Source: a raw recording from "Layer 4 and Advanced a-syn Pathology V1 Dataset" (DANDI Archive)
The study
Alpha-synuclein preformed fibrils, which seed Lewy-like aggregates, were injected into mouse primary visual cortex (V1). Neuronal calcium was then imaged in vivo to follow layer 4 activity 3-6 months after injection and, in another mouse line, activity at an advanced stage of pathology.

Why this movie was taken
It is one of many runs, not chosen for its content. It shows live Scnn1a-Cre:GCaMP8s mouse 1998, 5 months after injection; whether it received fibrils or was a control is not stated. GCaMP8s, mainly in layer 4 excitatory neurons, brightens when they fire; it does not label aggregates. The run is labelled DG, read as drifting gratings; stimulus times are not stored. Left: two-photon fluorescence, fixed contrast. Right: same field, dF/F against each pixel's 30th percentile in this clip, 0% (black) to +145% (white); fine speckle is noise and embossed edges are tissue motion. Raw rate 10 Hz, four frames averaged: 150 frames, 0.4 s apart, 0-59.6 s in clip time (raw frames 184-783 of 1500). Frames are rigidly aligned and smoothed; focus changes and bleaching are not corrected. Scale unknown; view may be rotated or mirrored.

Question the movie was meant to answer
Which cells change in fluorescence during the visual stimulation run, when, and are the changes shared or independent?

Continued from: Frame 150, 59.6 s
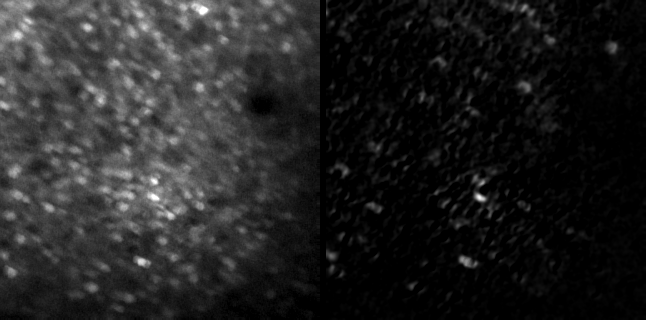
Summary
Layer 4 excitatory neurons receive visual input relayed through the thalamus. Spiking lets calcium enter, GCaMP8s brightens, and the signal fades as calcium is cleared. Over this minute, small scattered subsets of neurons took turns being active, separated by shared lulls. Activity was sparse at 0 s, then spread with a neuropil rise at 0.8 s. A partly shared group was up at 4.4 s, near baseline at 7.2 s and partly back by 8.4–9.6 s. Strong neurons then followed separate schedules, including a lower-left and a central cell at 12.8 s. Lulls also came near 3.6, 11.2, 19.2, 23.2, 27.6, 31.2, 34.4, 39.2, 50.8, 54.8 and 58.4 s, most followed by staggered recruitment, but at 20.8 and 24.0 s ten or more cells switched on within one 0.4 s frame. Around 34.0 s, neuropil collapsed while a central neuron stayed intense. Four lower neurons remained active from about 37.6 s; three faded separately between 44 and about 52 s, while the strongest stayed active to about 56.8 s. Neuropil surges of roughly 10–20% accompanied many handovers, strongest in the upper tissue at 20.8 s and in the lower tissue at 37.6–49.2 s, probably reflecting shared input plus some tissue motion. Motion obscured the final restart at 59.6 s.

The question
The movie answers partly. It shows clearly that scattered layer 4 somata change, including the lower-left neuron (12.0–14.0 s), the central neuron at 33.6–34.4 s, adjacent cluster neurons (28.8–30.0 s) and the persistent lower group. Changes are mixed: the lulls at 7.2, 27.6 and 39.2 s, with raw somata sharp or distinct, and the abrupt joint onsets at 20.8 and 24.0 s favour a shared component, whereas staggered onsets and different decays (31.6–34.4, 52.4–54.8 s) show independent timing. Because neuropil light also spreads into silent somata, part of the sharing among faint cells is not their own firing. Focus shifts and motion (35.2, 42.0, 57.2, 59.6 s, and less clearly 12.4 s) make faint changes uncertain. Without stimulus times, no response can be assigned to a grating; tuning and any synuclein effect remain untested.

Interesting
1. Four lower neurons stayed active through the 39.2 s lull, and at 39.6 s all four rebrightened in the same frame, with neuropil rising mainly in their part of the tissue. This could mean shared tuning or retinotopic input, recurrent excitation or abnormal excitability. Persistence and the joint rebrightening are fairly certain; the cause is unknown. Test whether it repeats across trials and in darkness, comparing fibril-injected and control mice and checking aggregates afterwards in the same cells.

2. Two adjacent cluster neurons became intense together at 28.8 s, but by 30.0 s one had dimmed sharply. Common input with different adaptation, inhibition or calcium clearance could explain this. I am moderately confident the cells differ. Measure tuning and noise correlations, with paired recording or faster imaging.

3. Neuropil surges recurred every few seconds through the whole clip, with no significant regular period, and changed their place in the tissue. In layer 2/3 of mouse V1, neuropil responds strongly to gratings and also shares stimulus-independent fluctuations over at least 200 µm (PMC5519560), so stimulus, arousal or movement could each contribute. The shifting location argues against a simple brightness artefact; the cause is of low confidence, because motion overlaps several surges. Align the full run with stimulus, pupil and locomotion records, and correct motion using a calcium-insensitive label.

